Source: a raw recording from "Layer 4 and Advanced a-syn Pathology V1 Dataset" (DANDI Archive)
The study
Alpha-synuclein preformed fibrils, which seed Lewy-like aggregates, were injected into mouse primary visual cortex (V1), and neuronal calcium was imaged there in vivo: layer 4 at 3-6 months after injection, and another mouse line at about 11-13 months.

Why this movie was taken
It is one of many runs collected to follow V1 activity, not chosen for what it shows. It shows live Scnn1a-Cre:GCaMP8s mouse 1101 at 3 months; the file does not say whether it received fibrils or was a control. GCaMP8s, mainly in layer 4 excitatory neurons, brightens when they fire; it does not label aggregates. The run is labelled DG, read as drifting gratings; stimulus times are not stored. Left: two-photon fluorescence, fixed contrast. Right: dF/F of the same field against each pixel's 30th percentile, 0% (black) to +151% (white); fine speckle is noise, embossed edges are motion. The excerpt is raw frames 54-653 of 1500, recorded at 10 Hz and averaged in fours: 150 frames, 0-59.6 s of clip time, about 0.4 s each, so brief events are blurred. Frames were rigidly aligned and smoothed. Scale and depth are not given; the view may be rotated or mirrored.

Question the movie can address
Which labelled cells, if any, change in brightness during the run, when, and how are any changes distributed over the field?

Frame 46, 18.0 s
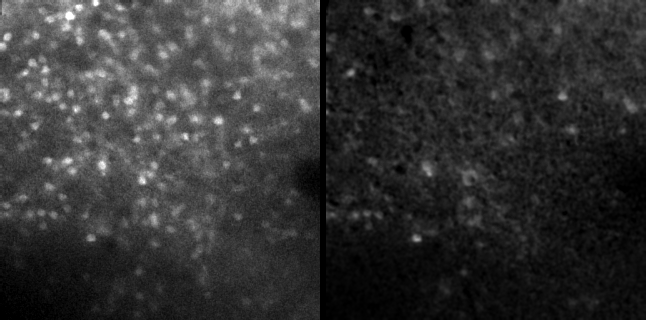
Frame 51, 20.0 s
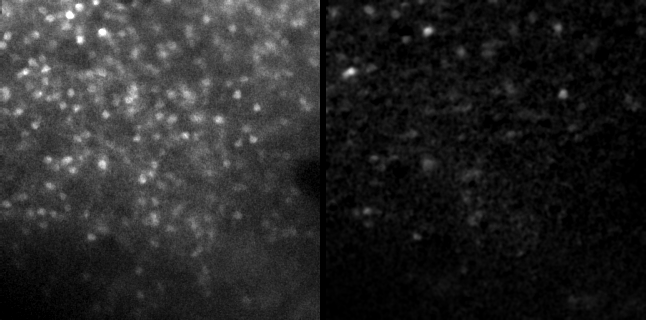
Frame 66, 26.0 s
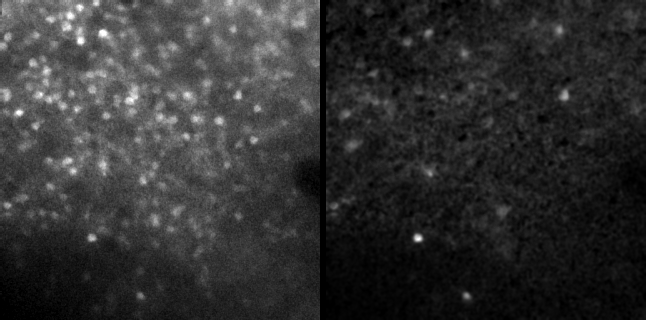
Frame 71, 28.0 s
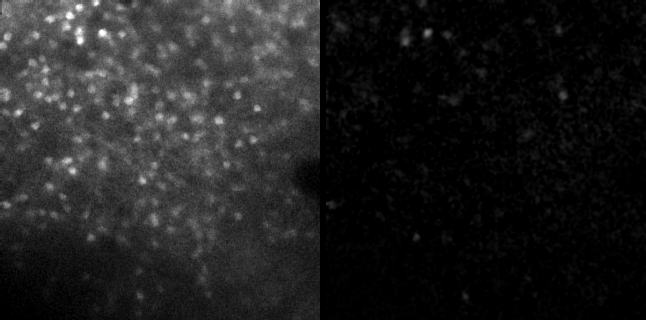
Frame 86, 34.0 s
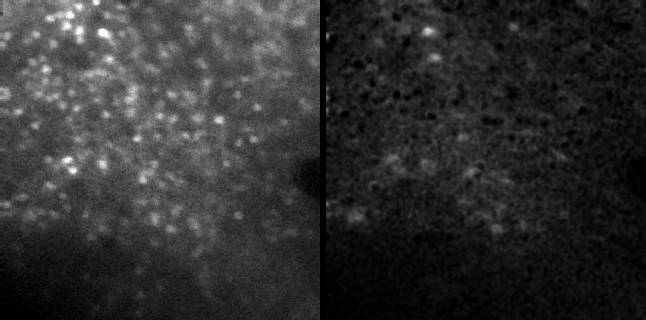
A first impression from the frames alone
Recurring neurons respond in runs of consecutive 4 s cycles, then skip several. Seen: the sparse-border neuron is active near 18, 22 and 26 s, missing near 30-34 s, active in bouts from 36 to 50 s, then missing near 54-58 s. The vessel-side neuron is most evident from about 18 to 32 s and again at 54-56 s. The close pair is active near 48, 50 and 54-57 s but not prominent earlier. The notes record recurrence but not this grouping. Inference: gratings stepped through directions in order would drive a tuned cell on adjacent cycles and again at the opposite direction. Slowly drifting excitability would also give runs, whereas randomly ordered directions with independent trials would not.

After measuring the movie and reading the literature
Bright spells across grating cycles mostly look ordinary
One visual-cortex cell clearly brightens in groups of consecutive 4-second cycles, but across the field only 5 of 76 cells group more than chance, about what chance alone gives, and similar persistence appears in recordings labelled spontaneous.

The tests that would settle the claim, the stimulus order and all 1500 raw frames, cannot be run here. Those that can mostly go against it. Of 76 distinct cells, 5 have unusually long runs of bright cycles, about what chance gives; after removing slow trends it is 2 of 83. None of 73 shows runs of fresh rises.

What is really visible is narrower. The field follows a 4.0 s rhythm. The neuron at the sparse border is bright for three cycles, quiet for two, bright for four and quiet for two, as the first reader said, but its runs do not beat shuffled cycles (p=0.10). The brighter cell of the close pair is strong in the last four cycles (p=0.006, uncorrected). The vessel-side and edge cells are at chance. 

The field as a whole does show a small tendency to persist: peak brightness changes state less often than expected (4.92 runs against 5.99, p=0.0005), shrinking to 5.43 against 5.98 (p=0.04) once trends are removed. A simulation of independent responses, averaged as in the clip, reproduces both this and the absence of runs in fresh rises if brightness lasts 3-4 s. That is long for the indicator, so I infer sustained firing or slow change. Some measurements lean the other way: a weak cycle-to-cycle correlation survives correction for a 2 s decay (p=0.013), and a second grating movie of this mouse shows runs of fresh rises, as does one spontaneous movie.

The stimulus is not required. Both recordings labelled spontaneous show peak runs on an imaginary 4 s grid, though one has only 10 cells and loses significance after detrending (p=0.14). Rise times follow the rhythm in grating runs but not in spontaneous ones. 

An ordered sequence of eight directions should produce rebounds four and eight cycles later, which are absent; twelve directions are not excluded by 11 cycles. A shared order across movies gave only uncorrected hints.

Processing matters. The 0.4 s averaging is too short to join 4 s cycles, but the 60 s excerpt limits power and the falling baseline creates part of the apparent grouping. Measurements used the left panel, avoiding the display's own baseline. Residual shifts are at most 0.5 px; small focus changes remain possible.

The cause is untested: no behaviour, stimulus times or treatment are stored. The nearest opened paper already reports visual-cortex timescales that hardly depend on stimulation (PMC11373856). What remains is a correct description of one or two cells, not a new property of the population.

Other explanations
1. Drifting excitability that makes cells re-respond in runs: about 20%. For: border cell, p=0.013 above, and 12 of 69 cells significant in DG 1101b after detrending and tau 2 s removal. Against in this clip: fresh rises 0 of 73 cells.
2. Gratings stepped through directions in order: about 8%. Simulated 8-direction order gives rebounds of +0.15 and +0.30 at lags 4 and 8; data -0.17 and -0.02. Sixteen directions predict lag 1 +0.18; data -0.09. Twelve predict +0.13 at lag 1 and +0.10 at lag 6; data -0.09 and +0.06, not decisive. The rise measure itself penalises runs when decay is slow, so this is weakened evidence; other DG movies also show no rebound at lags 4 or 8 in decay-corrected data.
3. A fixed order shared across movies: best match r=0.87 (main and 1101b, p=0.0135, 5 cycles) and 0.32 (1101b and 1161, p=0.011), each the best of several shifts and uncorrected; not established.
4. Focus drift or motion: about 5%; small z shifts are not excluded.
5. Fibril effect: untestable, treatment not stored.

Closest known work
Nearest opened: PMC11373856 (passages): spiking timescales in mouse visual areas are rather invariant between natural movies and spontaneous activity. Same: persistence does not need the stimulus. Differs: spikes and autocorrelation, not grating-cycle runs. Nothing of general interest is left as new; only this description of one clip.
PMC8397750 (opened, passages): V1 responses to repeated movies vary in gain across trials and weeks. Differs: natural movies, longer times.
PMC8643497 (opened, passages): raised spontaneous activity and synchrony in somatosensory layer 2/3 nine months after striatal fibrils. Differs: area, layer, question.
PMC11785254 (opened, passages): cortical hyperexcitability after seeding; no grating-cycle analysis in the passages read.
PMC11076042 (abstract only): model of slow excitability fluctuations.
PMC10312261 (abstract only): slow brain-wide correlated activity.

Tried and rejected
Mean minus pre-cycle baseline is biased against runs and was not used. The first main-clip phase estimate (18.0 s) was late; the run tests use 17.2 s, but the lag correlations in a check still use 18.0 s. My earlier statement that decay alone could not produce the peak runs was wrong: a check tried tau only to 2.4 s, and a check shows 3-4 s suffices. Same cells could not be compared between the two 1101 DG runs because the fields differ. Tests that cannot be run: all 1500 raw frames, true stimulus order, running or pupil, treatment.

